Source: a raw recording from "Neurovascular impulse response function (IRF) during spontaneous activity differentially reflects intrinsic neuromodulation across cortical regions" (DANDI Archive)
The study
The authors use widefield imaging of dorsal cortex in awake, head-fixed mice to compare spontaneous neuronal activity, neuromodulator release and haemodynamics while tracking arousal.

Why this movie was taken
It is one of many resting-state recordings, not chosen for any event; no stimulus or drug is stated. The mouse is a female Thy1-jRGECO1a with EEG electrodes and windows over both hemispheres, anterior up (picture may be rotated or mirrored). Left: neuronal calcium (jRGECO1a). Middle: norepinephrine (GRAB-NE). Right: total haemoglobin (blood volume). All show the same field as change from each pixel's clip median; brighter is more, and contrast is set separately for each panel. Single cells are not resolved. The clip covers 0-54 s in 181 frames, 0.3 s apart; the middle and right panels are sampled every 0.6 s with one frame interpolated between. Fluorescence was corrected for haemoglobin absorption, but vessel artefacts can remain; we corrected no motion or bleaching. Scale not recorded. Pupil diameter rises from 46% to 63% of eye diameter by 20-22 s (recording median 47%) and is 51% at the end; body movement peaks at 6-8 s and 18-22 s.

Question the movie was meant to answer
How do spontaneous calcium, norepinephrine and blood volume vary together across cortex, and does their relation depend on arousal?

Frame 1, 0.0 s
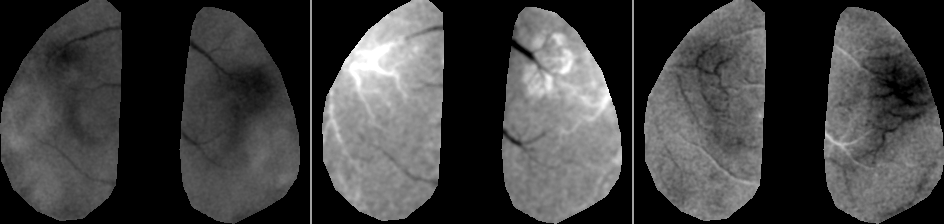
This is the dorsal cortex of an awake mouse, where three coupled players are followed together. Excitatory neurons, mainly pyramidal, carry jRGECO1a, so its signal reports pooled calcium activity. Locus coeruleus axons spread widely through cortex and release norepinephrine, sensed by GRAB-NE. Pial and penetrating vessels set local blood volume, read as total haemoglobin. In other work, local activity dilates arterioles about a second later, whereas norepinephrine, which rises with arousal, can constrict them [PMC12516802]; the recording asks how these influences combine at rest.

The animal starts calm and still, with its pupil near the recording median. Calcium is low and already uneven: an anterolateral patch in each hemisphere lies below its surroundings, a roughly mirrored pattern that suggests bilaterally coordinated activity. Blood volume is also low there, most strongly in one hemisphere, where branching vessels stand out dark, probably arterioles narrower than their clip-typical calibre. Some larger vessels nearer the midline hold more blood than usual.

Parenchymal GRAB-NE is already about 2% above its clip median, although the small pupil gives no reason to expect high norepinephrine; the low blood volume, by absorbing less light, could account for part of that. Its brightest anterolateral streaks trace a vessel tree, and rounded patches brighten the front of one hemisphere, so neither should be read as local release. One frame cannot establish which signal leads.

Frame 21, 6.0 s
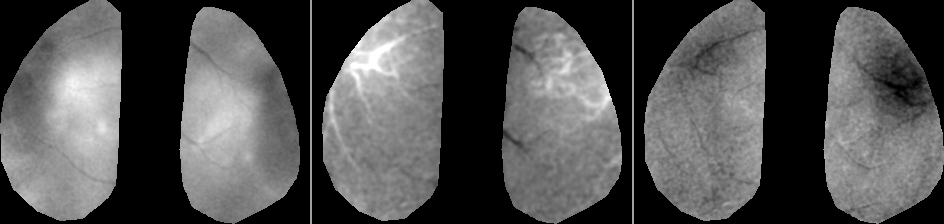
Medial cortex in both hemispheres enters a strong, shared active state as the animal begins its movement bout. Before this, calcium fluctuates within a second or so: lateral patches flare in both hemispheres near 1.2 s, a broader rise comes at 3.0 s, and at 4.5 s paired anterolateral troughs deepen while a lateral patch behind them stays active on one side, as expected of callosal or shared thalamic drive. By 5.1 s activity favours medial cortex, and by 6.0 s it is far brighter there while lateral cortex stays low. This probably recruits limb and trunk sensorimotor areas, though no area map confirms it.

Arterioles are already following these small fluctuations. Blood volume rises by roughly 1 µM to 2.4 s and again, more weakly, to 4.2 s, each about a second after a calcium rise. Between 5.4 and 6.0 s the dark branching vessels fade and volume becomes more even, except in the anterolateral patch. Arteriole dilation could contribute, but vessel patterns change in the norepinephrine signal too, so brain movement may explain part of this fast change. Parenchymal GRAB-NE is slightly lower, not higher, giving no sign yet of arousal-linked release.

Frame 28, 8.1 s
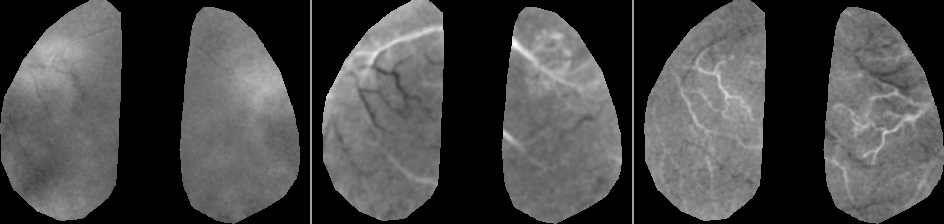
The movement-linked activity sweeps outward from medial cortex, and blood volume now follows. Calcium peaks medially at 6.3 s and by 6.6 s involves most of both hemispheres, strongest anterolaterally, while a lateral patch stays lower. By 7.5 s it has contracted to bilateral anterolateral foci, perhaps late-engaged face or mouth cortex, which weaken by 8.1 s. The medial drive is therefore brief, although movement lasts until about 8 s.

Arterioles dilate as this burst passes. Blood volume rises first in fine medial branches, between 6.0 and 6.6 s, then along progressively more lateral, probably upstream, segments until whole trees stand out by 7.5 s. That order fits dilation conducted back toward the supplying arteries, as sensory stimulation produces in other work [PMC7481125], and its smooth course makes brain movement a weaker explanation. The outward spread of activity could impose the same order. The low-volume anterolateral region refills last, after its own calcium peak.

Parenchymal GRAB-NE falls by up to about 1% between 6.0 and 6.6 s, most clearly medially where vessels fill, so the bout brings no visible release. Its new dark branches match the dilated trees and so probably reflect uncorrected haemoglobin absorption.

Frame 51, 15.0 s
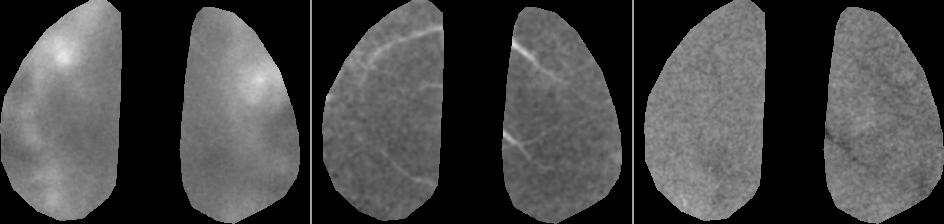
Anterolateral neurons keep firing after the bout, and their arterioles stay dilated with them. Calcium flares there repeatedly in both hemispheres until about 11 s, and lateral trunks stay distended to about 11.4 s in one hemisphere. Fine medial branches, whose neurons quietened by about 8 s, empty first. The long lateral filling therefore probably reflects continued local drive rather than slow vascular relaxation.

The same populations then fall silent together, in paired troughs at 12.3-13.8 s, without a reported movement bout. By 12.6 s the dilated trees are gone and faint narrowed branches appear, and the anterolateral blood deficit is deepest relative to its surroundings at about 13.8-14.4 s, a second or more after the troughs open, as expected if reduced activity lets arterioles narrow. Calcium rebounds abruptly in nearly the same foci at 14.1 s and flares again at 15.0 s, probably through shared thalamic or callosal input; the local deficit has nearly gone by 15.0 s, about a second after that rebound.

Parenchymal GRAB-NE rises by less than 1% while blood volume is low at 13.2-13.8 s, then falls back, with no sustained rise. Its dark branches fade with the dilated trees, strengthening the absorption explanation.

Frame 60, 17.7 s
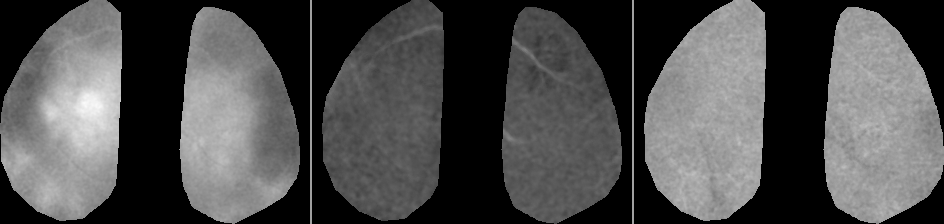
Medial cortex switches abruptly into a second bilateral active state, much like that at 6.0 s, just as the next movement bout approaches its 18-22 s peak. Before this, the anterolateral foci keep flickering: they fade by 15.3 s, partly return in both hemispheres at 16.2 s, and are gone by 16.8 s. From 17.1 s calcium surges across medial and posterior cortex while anterolateral cortex falls, and at 17.7 s one hemisphere is stronger, with two foci. The repeated layout suggests shared limb and trunk sensorimotor drive, while lateral populations lose input or are inhibited; calcium alone cannot separate these.

The arterioles have not yet responded to this surge. Blood volume is almost uniform, without the tree-like filling seen earlier, as expected less than a second into it. They do appear to have answered the earlier anterolateral rebound: blood volume there climbs by about 1 µM between 15.0 and 15.6 s, from below to slightly above the rest of the hemisphere, without filling a visible tree.

Parenchymal GRAB-NE is lower at 17.7 s, as at the first onset. Absorption or movement could cause this, so it shows no release yet.

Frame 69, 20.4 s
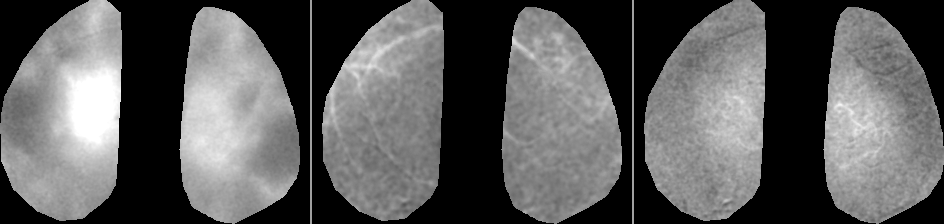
The second movement bout brings the strongest candidate so far for norepinephrine release: parenchymal GRAB-NE fluctuates upward by about 2.5% in both hemispheres from its 18.0 s low and is broadly higher at 20.4 s, as the pupil nears its maximum. In other mice, noradrenergic axons fire about a second before such dilations [PMC5105162]. Medial blood volume is also raised, which would dim uncorrected fluorescence, so residual absorption explains this rise poorly. But the high value rests on a single time point, and the brightest anterolateral GRAB-NE lines are still vessels and should be discounted.

Medial neurons fire in repeated bilateral pulses, strong at 18.0 and 19.2 s, weaker at 18.6 and 19.5 s, then intense again at 20.4 s, mainly in one hemisphere. At 18.9 s activity briefly includes anterolateral and lateral cortex.

Fine medial arterioles fill by 18.6 s, about a second after the surge, stand out most near 19.2 s, then partly fade despite renewed activity. Unlike the first bout, filling does not reach the lateral trunks; anterolateral blood volume falls by over 1 µM to 19.8 s and dark branches appear. Anterolateral neurons are mostly quiet, so weaker local drive could explain this; norepinephrine-driven constriction around an active focus is an alternative, and brain movement probably contributes to the fastest changes.

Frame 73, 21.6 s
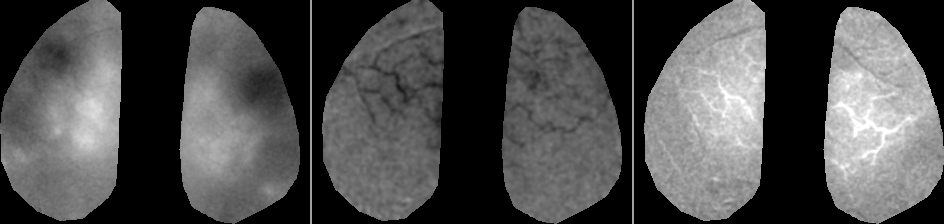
The last strong pulse of the second bout sweeps out of medial cortex, and the arterioles refill behind it. Calcium spreads to anterior and anterolateral cortex in both hemispheres by 20.7 s. Medial activity dips at 21.0 s while anterior and lateral cortex stay strongly active, briefly recovers at 21.3 s mainly in one hemisphere, and by 21.6 s paired anterolateral troughs have opened beside moderate medial activity. The spread resembles the first bout's medial-to-anterolateral order; inhibition or lost input could deepen the troughs.

Wider trees fill toward lateral trunks between 21.0 and 21.6 s, about a second after the intense pulse. Surrounding blood volume rises too, so any norepinephrine-driven constriction is not preventing dilation.

Parenchymal GRAB-NE drops by nearly 2% by 21.0 s and stays below its 20.4 s level despite the wide pupil. That fall is probably too fast for norepinephrine clearance alone, and blood volume hardly changes during it, so absorption by added blood does not explain it; brain movement or a change in oxygenation might. So brief a peak is weak evidence for release. From 21.3 s dark branches again roughly match filling arterioles, where absorption probably does contribute.

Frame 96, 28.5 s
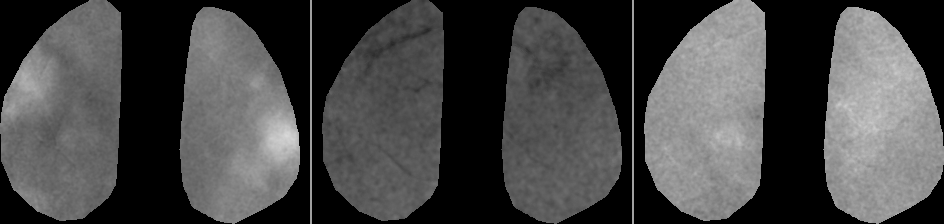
The second movement-linked response ends and cortex returns to small, lateral bursts. Medial neurons quieten by 22.8 s. The arterioles are fullest near 22.2 s and by 24.0 s nearly all of the tree-like excess is gone, sooner than the lateral trunks emptied after the first bout. Anterolateral firing is now weaker, so a shorter or smaller local drive is a simple explanation; norepinephrine-driven constriction remains possible.

Anterolateral activity returns at 24.0 s, then drops into shallow bilateral troughs at 24.3-24.9 s, and blood volume reaches a low at 25.2 s. Calcium recovers modestly in both hemispheres at 25.5 s, and blood volume then rises diffusely to a peak near 27.0 s, with fine medial and a few posterior branches filled. That delay of about 1.5 s fits neurovascular coupling, though a lateral burst at 26.7 s is too late to have started it. By 28.2-28.5 s lateral foci are strong in both hemispheres but not exactly mirrored, suggesting looser bilateral coupling.

Parenchymal GRAB-NE is lowest at 27.0 s, exactly when blood volume peaks, and has largely recovered by 28.2 s while the pupil stays wide. That brief mirror image fits residual absorption better than norepinephrine clearance.

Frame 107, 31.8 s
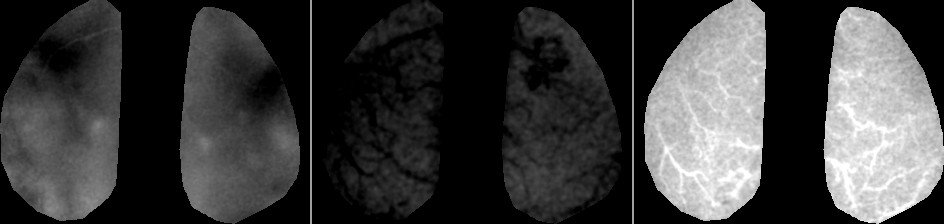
Arterioles across both hemispheres dilate strongly outside the two main movement peaks, so large dilations need not follow a major bout, though the animal is not fully still. Lateral calcium bursts fade by 29.1 s, then flicker until a broad bilateral burst at 30.6-30.9 s, strongest in nearly mirrored lateral foci and also high posteriorly. By 31.2 s small, nearly mirrored medial foci appear and anterolateral troughs open. By 31.8 s activity has fallen widely and the troughs deepen, probably through shared inhibition or lost input.

Blood volume already rises between 29.4 and 30.0 s in one hemisphere, the one whose lateral burst was larger at 28.2-28.8 s, so local coupling with a delay of about 1.5 s could explain this early step. The main filling, most striking in posterior and medial trees, comes between 31.2 and 31.8 s, about a second after the broad burst, while surrounding tissue also gains blood. The strong posterior activity helps explain why posterior trees fill most.

GRAB-NE drops steeply at 31.8 s, with dark branches matching many filled vessels. Residual absorption probably contributes heavily; falling norepinephrine could also release constriction, but these signals cannot separate the two.

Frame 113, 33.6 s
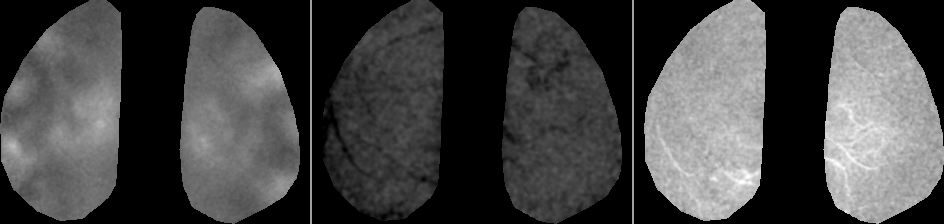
Arterioles empty from anterior to posterior while bilateral cortical activity recovers. Anterior and central trees lose most of their excess blood by 32.4 s; posterior trees and the tissue around them stay full, then fade until only fine branches and one lateral trunk stand out at 33.6 s. Posterior vessels probably received later or longer dilatory drive. In one hemisphere, medial branches re-emerge by 33.6 s, about a second after weak medial foci at 32.7 s, but the other hemisphere shows no matching refill.

Neurons leave the paired trough gradually: it persists to 32.4 s, shrinks toward the lateral margin, and is largely gone by 33.6 s, when medial and lateral-margin populations are active on both sides. Returning shared input or waning inhibition could explain this.

Parenchymal GRAB-NE rebounds by 32.4 s, then slips partly back. So brief a dip makes the earlier suggestion of falling norepinephrine unlikely. Dark lines outlasting the anterior volume excess suggest that oxygenation or movement artefacts also contribute.

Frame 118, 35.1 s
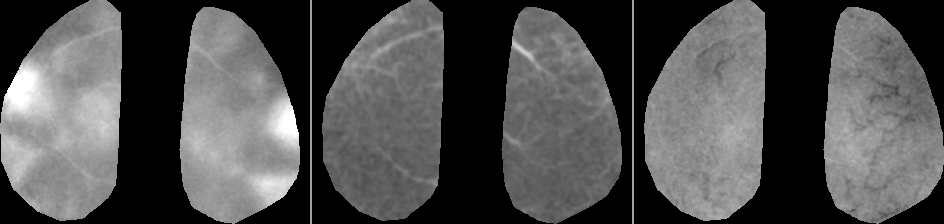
Arterioles narrow below their clip-typical calibre while cortex replays the medial-then-lateral activity sequence seen in both movement bouts, now with only a modest rise in movement and a wide pupil. Neurons quieten broadly by 33.9 s, and paired anterolateral troughs deepen by 34.2 s. Medial activity builds bilaterally to 34.8 s; within 0.3 s the troughs vanish and intense, nearly mirrored lateral foci ignite just behind them. Such synchrony suggests shared thalamic or callosal drive, perhaps with rebound from inhibition.

Posterior and medial arterioles lose much of their excess blood between 34.2 and 34.8 s; by 35.1 s dark branches spread through one hemisphere, with a few anteriorly in the other, as overall volume falls. Narrowing is strongest anterolaterally, where neurons have been silent for about a second, as expected of reduced drive; the new burst is too recent to dilate vessels.

Parenchymal GRAB-NE climbs steadily, so norepinephrine could be aiding constriction. However, less haemoglobin absorption would also raise it, and the same bright vessels emerge in the calcium signal, pointing to shared residual artefact.

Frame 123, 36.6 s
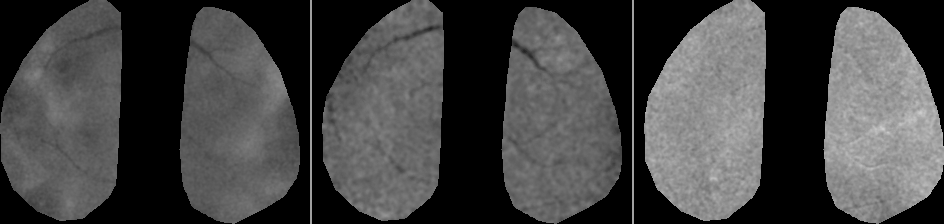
The constricted arterioles refill while the cortex falls quiet, about 1.5 s after the lateral calcium burst, broadly as expected of neurovascular coupling. That burst is very brief: the paired foci are gone by 35.4 s. A weaker bilateral rise follows at 36.0 s, in anterolateral, lateral and medial patches, before activity drops broadly by 36.6 s.

Anterior and lateral blood volume stays low from 35.4 to 36.0 s, as dark branches in one hemisphere extend into a thicker trunk, while medial volume stays near its usual level. By 36.6 s volume is higher and almost even, and fine branches in that hemisphere hold excess blood. The near-uniform recovery reaches well beyond the lateral foci, so a shared vascular influence or brain movement may contribute.

Parenchymal GRAB-NE rises to about 2% in both hemispheres at 36.0 s, then falls by nearly as much within 0.6 s as volume recovers. The rise is larger than the small fall in blood volume would lead one to expect, and the pupil is wide, so some norepinephrine release is possible. The collapse is too abrupt for clearance, though, and large vessels flip from bright to dark with it, in the calcium signal too, so residual haemoglobin or movement artefact contributes.

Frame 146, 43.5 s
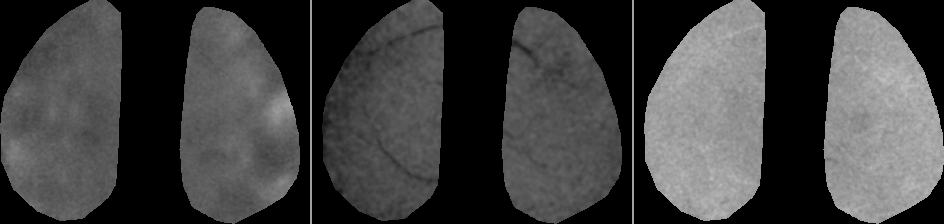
The arterioles constrict and refill about a second behind local neuronal silence and recovery. Anterolateral neurons fire strongly in both hemispheres at 37.8 s, then drop within 0.3-0.6 s into paired troughs that deepen to 38.7 s while medial cortex also dims. By 39.0 s dark, narrowed trees spread through central cortex on both sides and persist to 39.6 s, as expected if dilatory drive falls. Lateral activity then returns, strongest in one hemisphere at 39.6 s, and by 40.2 s blood volume has recovered broadly, more in that hemisphere, where a fine branch fills.

Lateral populations fire in strong, patchy bilateral bursts at 40.8 and 41.1 s, the second larger on one side, and an anterolateral burst in the opposite hemisphere follows at 42.0 s. No arteriole tree fills by 42.3 s, so these bursts are coupled weakly at best. At 43.5 s activity is mostly lateral in one hemisphere, so bilateral coupling has loosened.

Parenchymal GRAB-NE swings opposite to blood volume, low at 37.2 s, about 1% high at 39.6 s and low again from 40.2 s. The pupil stays wide and steady over these last seconds, so waning arousal does not explain the low; residual absorption by the raised blood volume is more plausible.

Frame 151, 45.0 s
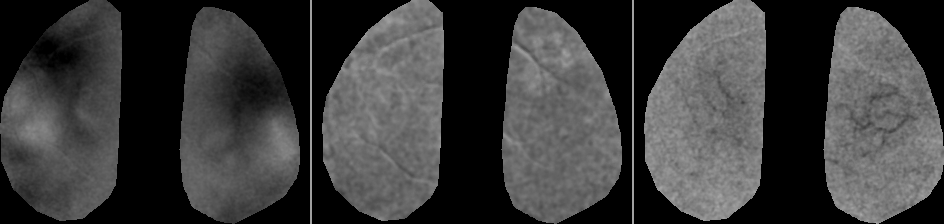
Cortex splits into neighbouring active and silent territories, mirrored across the hemispheres, as the animal becomes nearly still. An anterolateral burst at 43.8 s, stronger in one hemisphere, gives way by 44.1 s to bilateral troughs that deepen through 45.0 s. Lateral populations just behind them become active, first mainly on one side at 44.4 s, then on both. At 35.1 s similar foci replaced the troughs; here both coexist, so they probably reflect separately driven areas or lateral inhibition, not simple rebound.

Arterioles narrow, with fine dark branches from 44.4 s growing into central trees in both hemispheres, denser in one, as overall blood volume falls. The first branches appear too soon to be a response to the troughs, and may follow earlier weak activity; by 45.0 s, about a second into the silence, reduced drive could be adding to them.

Parenchymal GRAB-NE jumps by about 1% between 44.4 and 45.0 s, after narrowing begins, so norepinephrine does not visibly trigger it. Release may contribute, but falling absorption and paired bright-dark vessel edges, suggesting brain movement, make the jump ambiguous.

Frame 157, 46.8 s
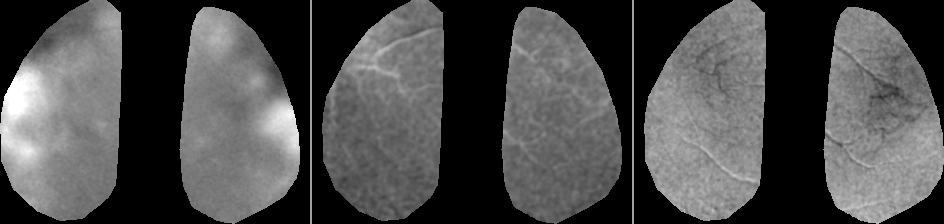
Anterolateral cortex stays silent for over two seconds before intense lateral bursts ignite in both hemispheres, resembling 35.1 s. The paired troughs deepen to 45.6 s, while lateral foci flicker and weaken. The silence spans the stillest stretch since the clip's opening seconds, and movement picks up as it ends, so reduced movement-related input is a plausible cause. Medial and posterior activity recovers modestly by 46.5 s; by 46.8 s nearly mirrored lateral populations fire strongly and the troughs shrink to the anterolateral margin. Shared thalamic or callosal drive probably synchronises them, and rebound from inhibition is again possible.

Arterioles now match the earlier silence better. Central narrowed trees fade as posterior and medial blood volume rises by 46.2 s, leaving low-volume branches mainly in anterolateral territory, about two seconds after the troughs opened. Reduced dilatory drive fits this. The new burst is too recent to contribute.

Parenchymal GRAB-NE falls by 46.2 s as blood volume rises, then partly recovers, while large vessels flip from dark to bright. This brief reversal favours residual absorption or movement artefact over release at 45.0 s. The rounded anterior GRAB-NE patches in one hemisphere, present at the start of the clip, brighten again to 45.6 s and fade; they strengthen and weaken with the surrounding signal, so they probably amplify it rather than mark a separate event.

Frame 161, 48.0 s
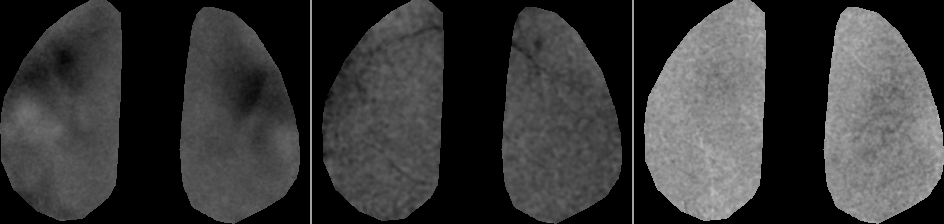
Cortex repeats the 35.1-36.6 s sequence of a brief lateral burst and then widespread quiet, but this time the arterioles refill only partly. Lateral activity collapses by 47.1 s, lingering anterolaterally in only one hemisphere, and is nearly even by 47.4 s. Paired anterolateral troughs then open again beside weak medial activity and deepen by 48.0 s, with faint lateral foci behind them. The recurring, mirrored layout suggests shared inhibition or lost input.

The narrowed anterolateral arterioles persist to 47.4 s. By 48.0 s blood volume there has returned to its usual level in the hemisphere where activity lingered, erasing most of its dark branches, while the other hemisphere keeps a clear anterolateral deficit. That lateral difference and the delay of about a second fit local coupling to the burst; elsewhere volume changes little.

Parenchymal GRAB-NE climbs to 47.4 s, then falls by more than 1.5% within 0.6 s, its vessels flipping from bright to dark. Blood volume rises too little overall for absorption to explain most of that fall, and it is too fast for clearance, so brain movement or oxygenation is a likelier contributor. The focal calcium troughs are not explained by either.

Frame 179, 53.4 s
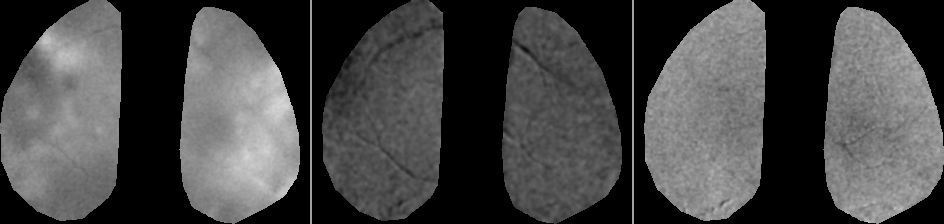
Cortical neurons sink into the deepest shared quiet seen in the later part of the clip, then recover into brief lateral bursts. Paired anterolateral troughs widen and deepen to 49.8 s while other areas dim, and then end within 0.3-0.6 s, so that by 50.4 s anterolateral activity is back in both hemispheres. An intense, nearly mirrored lateral burst follows at 52.2 s. After a shallower, mainly one-sided trough at 52.5 s, activity rises broadly from 53.1 s, strongest laterally and posteriorly in that hemisphere, with an anterolateral focus in the other.

Arterioles narrow in roughly the silent territories: dark branches persist in one hemisphere, reappear in the other by 49.2 s, spread anteriorly by 49.8 s, and mostly clear by 51.6 s, a second or more after the neurons recover. Reduced dilatory drive fits. No tree fills clearly after the 52.2 s burst, and central volume dips again by 53.4 s; the final burst is too recent to have evoked a full response.

GRAB-NE rises broadly to 49.8 s, even in posterior cortex with little volume loss, so some release is possible, but it falls again by 51.6 s; bright vessels and recurring anterior patches keep artefact in play.

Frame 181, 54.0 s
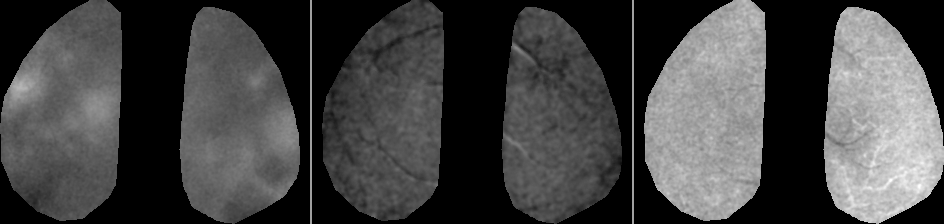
The last lateral burst collapses within 0.3 s, and arterioles then fill mainly in the hemisphere where it was stronger, a lateralised match that supports local neurovascular coupling. By 54.0 s fine branches and wider posterior and lateral vessels there hold excess blood, while the other hemisphere gains volume only diffusely. The filling comes about 0.9 s after the burst began at 53.1 s, a usual delay in this clip. Paired bright-dark edges on GRAB-NE vessels in that hemisphere suggest brain movement also sharpens the pattern.

Neuronal activity meanwhile switches sides: lateral and medial foci flare in the other hemisphere, with only weak lateral foci opposite, so bilateral coupling is loose.

Parenchymal GRAB-NE falls slightly toward the lateral margins and shows no release. Across the clip, blood volume follows calcium by about 0.9-1.5 s in medial and anterolateral cortex but only weakly elsewhere, while GRAB-NE opposes blood volume with little or no delay. Two movement bouts with an ambiguous norepinephrine signal cannot establish how arousal alters the calcium-volume relation.

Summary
Pooled cortical neurons, the arterioles that supply them, and norepinephrine from locus coeruleus axons form a coupled system. Neurons fired in brief bilateral bursts, probably synchronised by shared thalamic or callosal input, and mean calcium tracked body movement (r about 0.84 in 2 s bins). Around the two movement bouts, medial cortex surged at 6.0 and 17.4-20.4 s, and activity then passed anterolaterally. Arterioles filled about a second after each surge began. In the first bout filling ran from fine medial branches to lateral trunks, which stayed full until about 11.4 s while anterolateral neurons kept firing. The second dilation came in two waves, at 18.6 and 21.6-22.8 s, and had nearly cleared by 24.0 s.

Outside these bouts, lateral bursts alternated with mirrored anterolateral troughs, as at 45.0 s. Arterioles still dilated strongly at 31.8 s, and repeatedly narrowed and refilled from 35 s onward, often about a second behind the troughs and recoveries. Parenchymal GRAB-NE moved opposite to blood volume throughout (r about -0.8). Real release could contribute, but vessel-shaped artefacts leave it uncertain.

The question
The movie answers this partly. Blood volume followed calcium by 0.9-1.5 s in medial (r about 0.5-0.6) and anterolateral cortex (0.4-0.5), but weakly elsewhere. The coupling was inconsistent: the 41.1 s burst filled no arteriole tree.

GRAB-NE was high when blood volume was low (0.0, 36.0, 45.0 s) and low when it was high (22.2, 31.8 s). Norepinephrine-driven constriction and residual haemoglobin absorption both predict that. The opposition had little or no delay, and GRAB-NE did not lead, which fits artefact better. GRAB-NE also ran against the pupil here (r about -0.7): it was highest in the first 6 s, when the pupil was smallest, and low from 22 to 34 s, when it was wide. The rises at 20.4 and 36.0 s exceeded what blood volume predicts, but each collapsed within 0.6 s.

Other clips of the dataset help. In two other mice, GRAB-NE followed the pupil (r about 0.75) and was nearly independent of blood volume (about -0.2). In another recording of this mouse it followed the pupil (0.8), so the sensor probably works, yet it still opposed blood volume (-0.6). The norepinephrine-insensitive sensor, in one control mouse, showed no such opposition (+0.3). The tight opposition is therefore not a general artefact of the method, but may be specific to this mouse. Two movement bouts cannot show whether arousal changes the coupling.

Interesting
1. Anterolateral populations fell silent together in both hemispheres (4.5, 12.3-13.8, 31.2-32.4, 34.2-34.8, 38.1-38.7, 44.1-46.5, 48.0-49.8 s), and most silences ended within about 0.3 to 0.6 s. The 44.1-46.5 s silence covered the stillest stretch since the opening seconds. This could be reduced movement-related input, shared inhibition or lost thalamic drive. I am confident of the pattern, not of the cause. Recording interneurons, or silencing thalamus or callosal axons while filming face and limb movement, would test it.

2. Arterioles filled from fine medial branches toward lateral trunks between 6.0 and 7.5 s, which suggests dilation conducted upstream through the vessel wall, as seen after sensory stimulation [PMC7481125]. My confidence is moderate: outward-spreading neuronal activity could produce the same order. Two-photon diameter measurements during focal stimulation, with endothelial conduction blocked, would separate them.

3. Rounded anterior GRAB-NE patches recurred in one hemisphere (0-6, 35.4-36.3, 45.0-45.6, 49.5-50.1 s) and turned darker than their surroundings when the overall signal was low (22.2, 31.8 s). The largest varied about 1.3 times as much as the tissue around it. Local sensor expression could amplify real release, but uneven optics or artefact at the tissue or window surface are at least as likely. My confidence in a biological origin is low. A norepinephrine-insensitive GRAB mutant in the same place, receptor blockade and histology would test it.

